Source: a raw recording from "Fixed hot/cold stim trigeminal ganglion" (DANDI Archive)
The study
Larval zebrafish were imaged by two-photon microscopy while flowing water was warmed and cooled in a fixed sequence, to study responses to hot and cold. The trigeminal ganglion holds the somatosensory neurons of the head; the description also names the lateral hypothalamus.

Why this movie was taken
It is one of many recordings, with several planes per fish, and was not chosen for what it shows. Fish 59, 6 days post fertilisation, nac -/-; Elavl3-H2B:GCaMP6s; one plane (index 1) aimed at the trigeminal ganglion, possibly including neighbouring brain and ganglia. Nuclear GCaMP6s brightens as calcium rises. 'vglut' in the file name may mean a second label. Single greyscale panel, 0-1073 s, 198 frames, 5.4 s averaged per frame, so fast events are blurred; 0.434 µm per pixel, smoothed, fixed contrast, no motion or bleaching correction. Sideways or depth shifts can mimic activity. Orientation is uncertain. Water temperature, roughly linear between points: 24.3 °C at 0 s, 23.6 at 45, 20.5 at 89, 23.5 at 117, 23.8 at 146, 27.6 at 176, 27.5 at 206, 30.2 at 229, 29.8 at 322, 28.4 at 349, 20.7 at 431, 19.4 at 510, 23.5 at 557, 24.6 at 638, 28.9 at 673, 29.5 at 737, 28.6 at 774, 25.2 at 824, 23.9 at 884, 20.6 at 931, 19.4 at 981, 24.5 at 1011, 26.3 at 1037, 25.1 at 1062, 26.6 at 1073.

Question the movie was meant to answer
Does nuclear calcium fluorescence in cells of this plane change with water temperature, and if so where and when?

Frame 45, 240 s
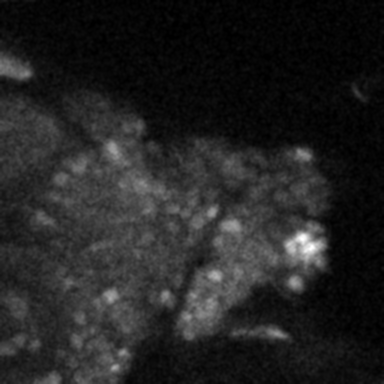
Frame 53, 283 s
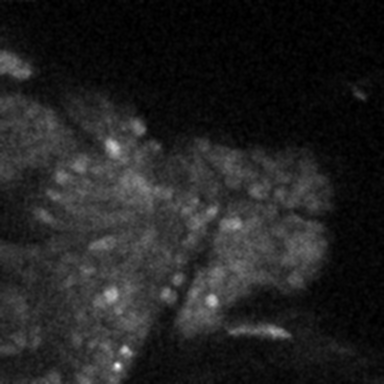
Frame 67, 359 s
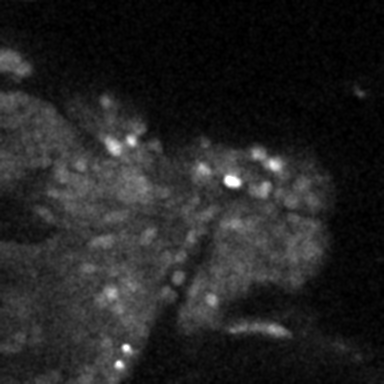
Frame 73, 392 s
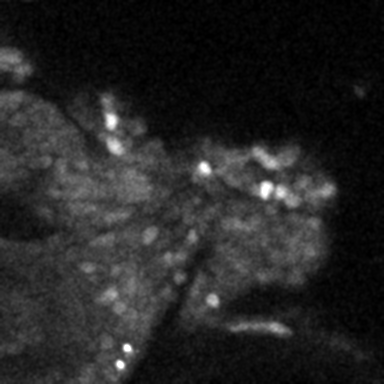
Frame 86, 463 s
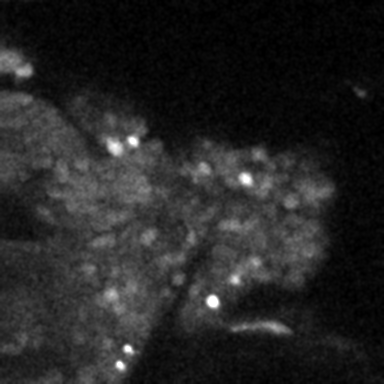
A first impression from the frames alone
A compact group of neurons switches nuclear calcium on and off as one unit during warming, with falls completed within about one frame. The frames show many adjoining nuclei, plus an edge neuron set apart from them, brightening together and going dark together (for example bright at 240 s and dim at 245 s, bright at 708 s and dim at 713 s, bright at 1024-1029 s and dim by 1035 s) while the cleft and the rest of the lobe look the same. Independent thermoreceptors would be expected to differ in threshold and decay, and H2B-GCaMP6s usually fades over several seconds. The unison suggests a shared drive: swimming or struggling triggered by warmth, lateral-line or touch afferents rather than heat sensors, coupling between cells, or a common inhibitory stop. The edge neuron taking part across less responsive cells argues for a functional class rather than local scatter.

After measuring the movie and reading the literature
Ganglion neuron cluster flashes on and off together
In a larval zebrafish given warm and cold water, a small patch of head sensory neurons lit up and went dark together in 16 bursts, all during warming; three other fish had similar patches and a few bursts in cool or mild water hint that temperature is not the only trigger, but the cause is untested.

What cannot be tested comes first: there is no tail recording, paralysis, cell marker or raw water temperature, so the cause of these bursts is inference.

What is seen is solid. At the outer tip of the ganglion's lower lobe, a knot of touching nuclei brightens and goes dark together. The core nuclei and the separate edge neuron correlate at 0.93 or more with no lag, and five control spots do not follow. The edge neuron joined 14 of 14 core bursts. The gap between it and the knot stays dark, so it is not scattered light. Image shifts are no larger in burst frames.

Could processing have made it? The 13-frame average hides lags below about 5 s and can inflate agreement, and touching nuclei share light. Neither explains the edge cell, the silent controls or the on-off pattern. Smoothing, fixed contrast and gamma do not change over time.

The quick falls are real but ordinary: 7 of 10 large bursts drop below 0.3 in one frame and 3 do not. This needs a decay constant of about 2-3 s or less, and about a tenth of events in other ROIs fall as fast. No inhibitory stop is required.

Similar groups appear in 3 of 5 other fish (60, 45, 80), with a weak, motion-confounded one in fish 53 and none found in fish 79. Fish 60's group is more spread out.

Is it heat? In the main fish 16 of 16 bursts came in warm epochs, and over five fish 80 of 83 were at 24 °C or above. That favours heat or something heat provokes. Against a plain thermometer, fish 80 fired at 18.8 °C and fish 60 at 20.6 and 23.8 °C, and the first burst came near 25 °C in fish 59 but near 31-32 °C in fish 45. Three cool bursts in two fish are few, and I have lowered my confidence for that.

Movement feedback leads at about 0.40. Away from the cluster, burst frames are slightly more blurred and changed when fish are pooled, but singly blur passes 0.05 in 1 of 5 and change in 3 of 5, and several main-fish measures are null. Ramps also move tissue. Heat afferents following unseen temperature ripples are close behind at 0.30; flow pulses, coupling and efferent control remain possible.

No source paper was found, and the record is silent. The nearest print, PMC10423815, describes touch-responsive trigeminal types and unexplained spontaneous transients, but no unison cluster in the passages read.

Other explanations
1. Heat-sensitive trigeminal afferents sharing a skin field and following temperature ripples missing from the simplified trace. About 0.30. For: 16 of 16 main-fish bursts, and 80 of 83 overall, at 24 °C or above; no burst on two of two main-fish rises that stop near 23.5 °C; bursts shrink on plateaus. Against: three bursts below 24 °C in two fish, one of them at 18.8 °C; first-burst temperature varies between fish. Needed and not available: raw temperature at the fish.

2. Flow or pressure pulses from switching the water, acting on touch or lateral-line afferents. About 0.13. For: bursts follow stimulus epochs. Against: no common lag across fish. Needed: flow record or constant-temperature flow.

3. Coupling between cells, or central efferent control with a common stop. About 0.10. For: zero lag and joint falls. Against: frame time too coarse; falls fit tau 2-3 s or less and occur in other cells; 3 of 10 large falls are slower.

4. Artefact (depth or sideways shift, light, scatter). About 0.03 in this movie. Against: only cluster and edge cell change, in place. In fish 53 motion is a real confound (rho 0.55).

About 0.04 is unknown.

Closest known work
Nearest: PMC10423815 (opened), calcium imaging of larval zebrafish trigeminal and anterior lateral-line neurons. Same: trigeminal afferents respond to touch in two functional types and show spontaneous transients of unknown source, possibly efferent. Differs: mechanical stimuli, no temperature; the two types had no anatomical mapping difference; no unison cluster in the passages read. Left as new: a compact group bursting in unison during warming, seen in 4 of 6 fish counting the main one.

PMC9522796 (opened): neonatal mouse trigeminal ganglion ex vivo. Same: correlated pairs lie closer together. Differs: about 1.9% of pairs, no obvious cluster, no stimulus.

PMC6947483 (opened): zebrafish posterior lateral line in fictive swimming. Same: motor activity acts on sensors together. Differs: mostly suppression; paralysed fish.

PMC12151342 (opened in part): temperature and swimming combined in brain neurons; passages read do not cover ganglion cells.

PMC12222022 (abstract only): mouse trigeminal heat and touch coding. Differs: mouse, no unison bursting in the abstract.

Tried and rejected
Common equipment rhythm: cross-fish correlations of plateau bursts at zero lag were mostly small (some pairs 0.47-0.55 in the first window only, fish 53-60 and 80-60, near zero in the second); no common lag. Pairs with fish 79 were set aside, because its best matches are scattered over brain and ganglion.

Depth or sideways shift in the main movie: rejected.

Fast fall as proof of an inhibitory stop: rejected.

Neighbour-average movement test returned nan and was dropped. The whole-frame movement score in a check was contaminated by the cluster and replaced by masked versions.

Slow focus-like groups from automatic clustering (main, fish 79, fish 45) were not used.

Fish 60's group is not as compact: it spans up to 46 µm, against 20-23 µm in the main fish, 80 and 45, and other ganglion cells light up in its 71 s burst.

